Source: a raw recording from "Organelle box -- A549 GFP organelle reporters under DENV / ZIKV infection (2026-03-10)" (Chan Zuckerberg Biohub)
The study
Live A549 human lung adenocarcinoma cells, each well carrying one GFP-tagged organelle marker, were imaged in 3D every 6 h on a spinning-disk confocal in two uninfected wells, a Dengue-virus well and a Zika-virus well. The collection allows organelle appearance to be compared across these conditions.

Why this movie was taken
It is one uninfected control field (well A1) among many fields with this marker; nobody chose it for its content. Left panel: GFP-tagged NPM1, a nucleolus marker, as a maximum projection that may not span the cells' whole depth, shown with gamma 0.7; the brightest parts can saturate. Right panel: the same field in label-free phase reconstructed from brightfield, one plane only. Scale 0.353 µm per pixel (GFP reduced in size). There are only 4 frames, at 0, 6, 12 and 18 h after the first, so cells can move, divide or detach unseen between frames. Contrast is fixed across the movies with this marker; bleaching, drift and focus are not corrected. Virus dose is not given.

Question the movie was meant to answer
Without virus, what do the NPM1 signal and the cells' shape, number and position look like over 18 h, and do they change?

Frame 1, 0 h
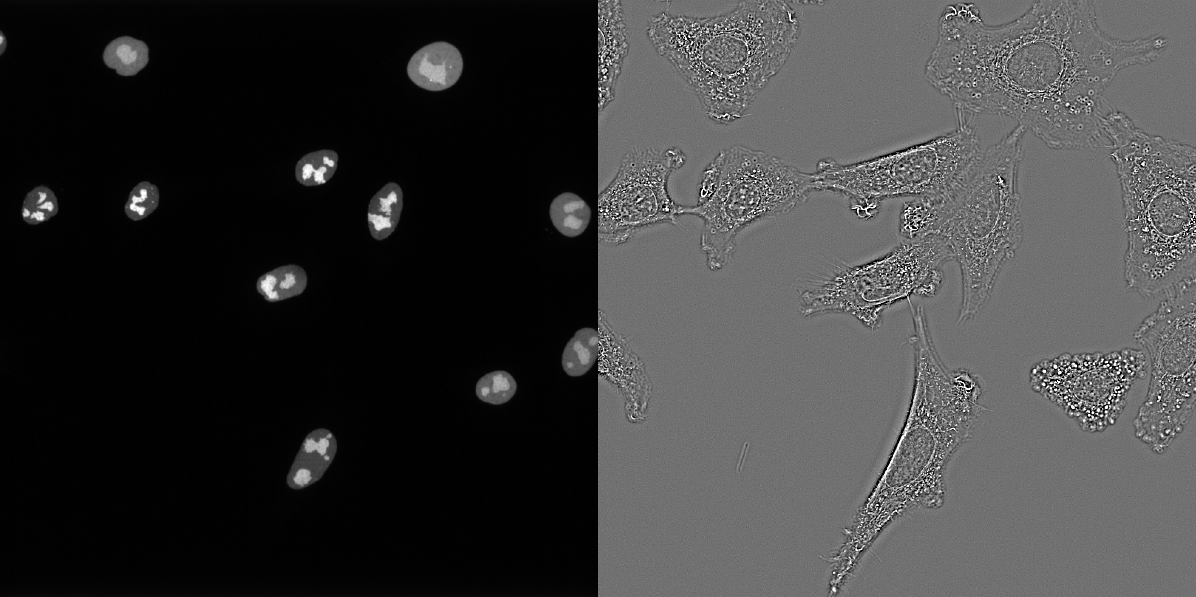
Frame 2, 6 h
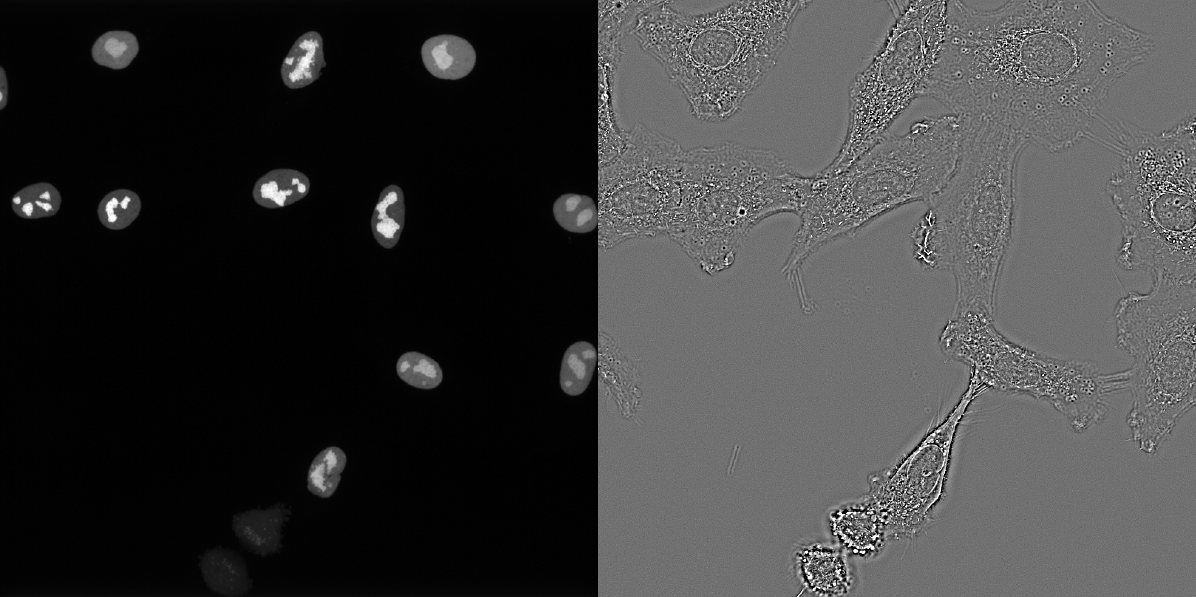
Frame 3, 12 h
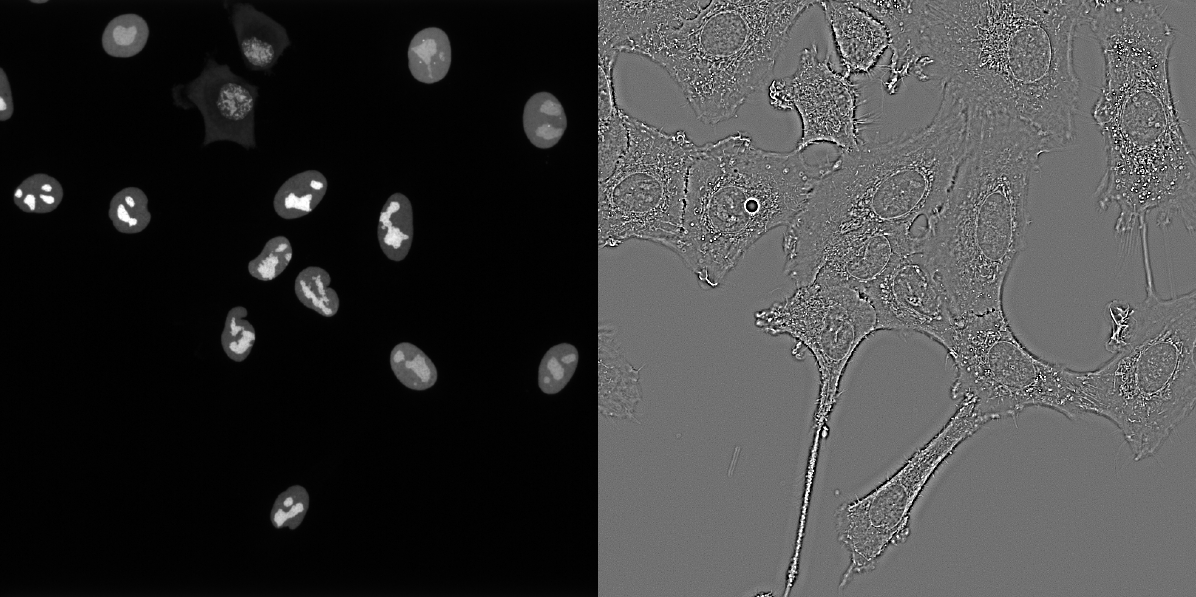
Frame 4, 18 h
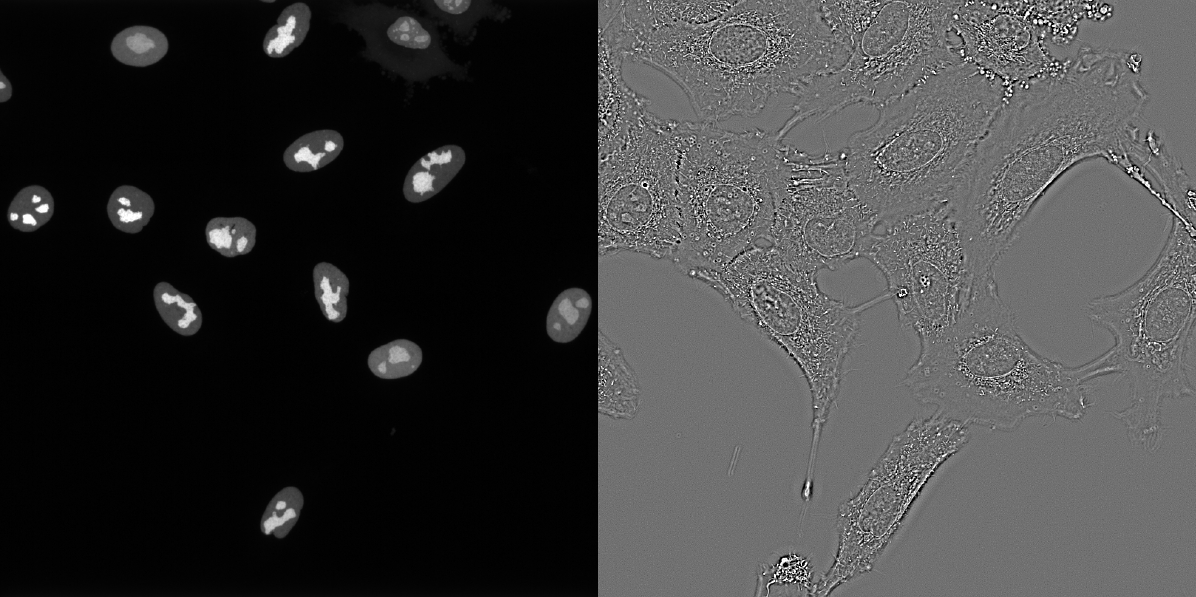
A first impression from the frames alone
Two lasting classes of NPM1 partitioning, in which dimmer nucleoli go with brighter nucleoplasm. Seen: about half the nuclei at 0 h have nucleoli only about twofold above nucleoplasm, the others roughly 3.5 to 6-fold. In the close-ups the low group differs in both compartments: its nucleoli are dimmer and its nucleoplasm is brighter, so tag amount alone would not simply scale one class into the other. Low-group nucleoli also look smoother in outline. Trackable members keep their class, and the likely daughters of the broad cell share it. Known: nucleoplasmic NPM1 can rise when its nucleolar binding partners are limiting or under nucleolar stress. Inference: the cells may hold an inherited difference in rRNA output, NPM1 supply or tag allele status. This would confound an infected-versus-control comparison if the mix differs between wells.

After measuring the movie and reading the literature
Two lasting NPM1-GFP cell types in one line
In this NPM1-GFP lung cell line, about a quarter of the nuclei measured hold the tagged protein only about 2 times denser in the nucleolus than around it and the rest about 5 times denser, with few in between, and cells that could be followed for 6 to 18 hours nearly all kept their type.

What cannot be tested comes first: why the cells differ. These files hold no genotype, antibody, DNA or rRNA readout, and no full-depth stack. The class difference itself is seen; inheritance is likely; cause is inferred.

NPM1 concentrates in the nucleolus and exchanges with a nucleoplasmic pool. In the main movie the nucleolus-to-nucleoplasm ratio splits into about 1.8-2.2 and 3.1-6.7. Over six movies 295 of 300 nucleus-frames lie outside 2.3-3.1; keeping lobed nuclei leaves 10 of 371 inside. Two modes beat one with or without nucleolar thresholding. Low nuclei are dimmer in nucleoli and brighter in nucleoplasm, so dose alone does not explain them, though over all movies their total GFP is 15% lower.

Could the processing have made this? Gamma was undone, and offsets keep the two modes. Clipping only understates high ratios. Both classes sit in single frames, so bleaching and display scale cannot separate them. A maximum projection that misses part of the depth could dim one nucleolus, but would not also brighten nucleoplasm or hold the ratio near 2 over frames. Full-depth data would still be the proper check. Reduced image size cannot create two modes.

Class was kept in 82 of 84 automatic six-hour links and 55 of 57 tracks; I judge the two exceptions mis-links, by eye. Few tracks span 18 h: six automatically (one low), plus three low nuclei followed by eye in the main movie. Neighbours share class beyond chance in every frame, for example 25 of 30. Three low families were traced by eye, two with the mother seen. Against easy reading, 11 of 20 nuclei with GFP around them, mostly fresh from division, are low whatever comes next, so the main-movie daughters prove nothing.

The mix is patchy between fields, even within well A1. A mean NPM1 ratio compared between wells would therefore be confounded; these few fields show no virus effect.

The best reading is a mixed reporter line with different tagged products or allele arrangements. The nearest opened paper, PMC5133708, shows stress or C-terminal mutation sending NPM1 to the nucleoplasm; new here are only the two lasting classes in one untreated line. A physiological difference stays open: phase contrast of low nucleoli is weaker overall (p=0.0004 per track) but convincingly so in only two of five fields, and it tracks the ratio within high cells.

Single-cell clones with the tagged locus sequenced, and total NPM1 and nascent rRNA stained, would decide. This is mainly a useful quality finding about the cell line.

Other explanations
1. Inherited physiological state (rRNA output, partner supply) with a normal fusion: 27%. For: lower phase contrast overall; continuous spread inside H; smaller nucleolar area fraction (0.21 against 0.24). Against: sparse gap and near-constant L ratio. Not excluded.
2. Cell-cycle stage or recent mitosis: 6%. For: 11 of 20 nuclei with surrounding GFP are low. Against: L cells held R near 2 for up to 18 h without cytoplasmic GFP; areas match.
3. Nucleolar stress, senescence or dying: 7%. For: stress sends NPM1 to nucleoplasm. Against: two L mothers appear to divide; R steady. One ZIKV nucleus goes from 1.8 to 4.4 by forming bright specks; strictly a class change, so ratio alone can be misled in infected wells.
4. Tag dose alone: 5%. For: L total GFP 15% lower over all movies. Against: nucleoplasm is brighter in L.
5. Virus as cause: under 2%. L cells occur in uninfected wells.
6. Projection, saturation or display: 3%. See full report.

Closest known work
Nearest: PMC5133708 (opened, passages). Stress moves EGFP-NPM1 from nucleolus to nucleoplasm through C275 glutathionylation, and the W288/290A mutant is nucleoplasmic. Same: opposite change in the two compartments; a C-terminal change can set it. Differs: acute treatment or transfected mutants. Left as new: two separated, lasting ratio classes inside one untreated tagged line.

PMC5838202 (opened, passages): NPM1.3 lacks the C-terminal 37 residues; NPM1c has a defective nucleolar localization signal. Gives plausible altered products; no cell classes in the passages.

PMC5827731 (opened, passages): NPM1 truncations change partition coefficient in droplets; cites phosphomimetic mutations that lower nucleolar partitioning. Mainly in vitro.

PMC4402611, PMC12346671, PMC11037917, PMC9349041: search results only, not opened; tagged knock-in lines, with clonal variability named in PMC12346671. No NPM1 classes in the openings.

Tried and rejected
- One continuous population: rejected by BIC with and without Otsu, and under black-point shifts. The gap is sparse, not empty.
- Saturation: clips only H, so H ratios are understated.
- Nuclear area difference: none.
- Phase contrast as tag-free proof: not accepted; uneven between fields. A 180-degree-rotated mask still gave 1.0-1.5, so part of the signal is position in the nucleus.
- More L cells in infected wells: not claimed; one field each, and A1 itself ranges from none to about 40%.
- Main-movie broad-cell daughters as proof of inheritance: not accepted (early G1).
- Full-depth sums, genotype, total NPM1, DNA, rRNA: cannot be run on these files.

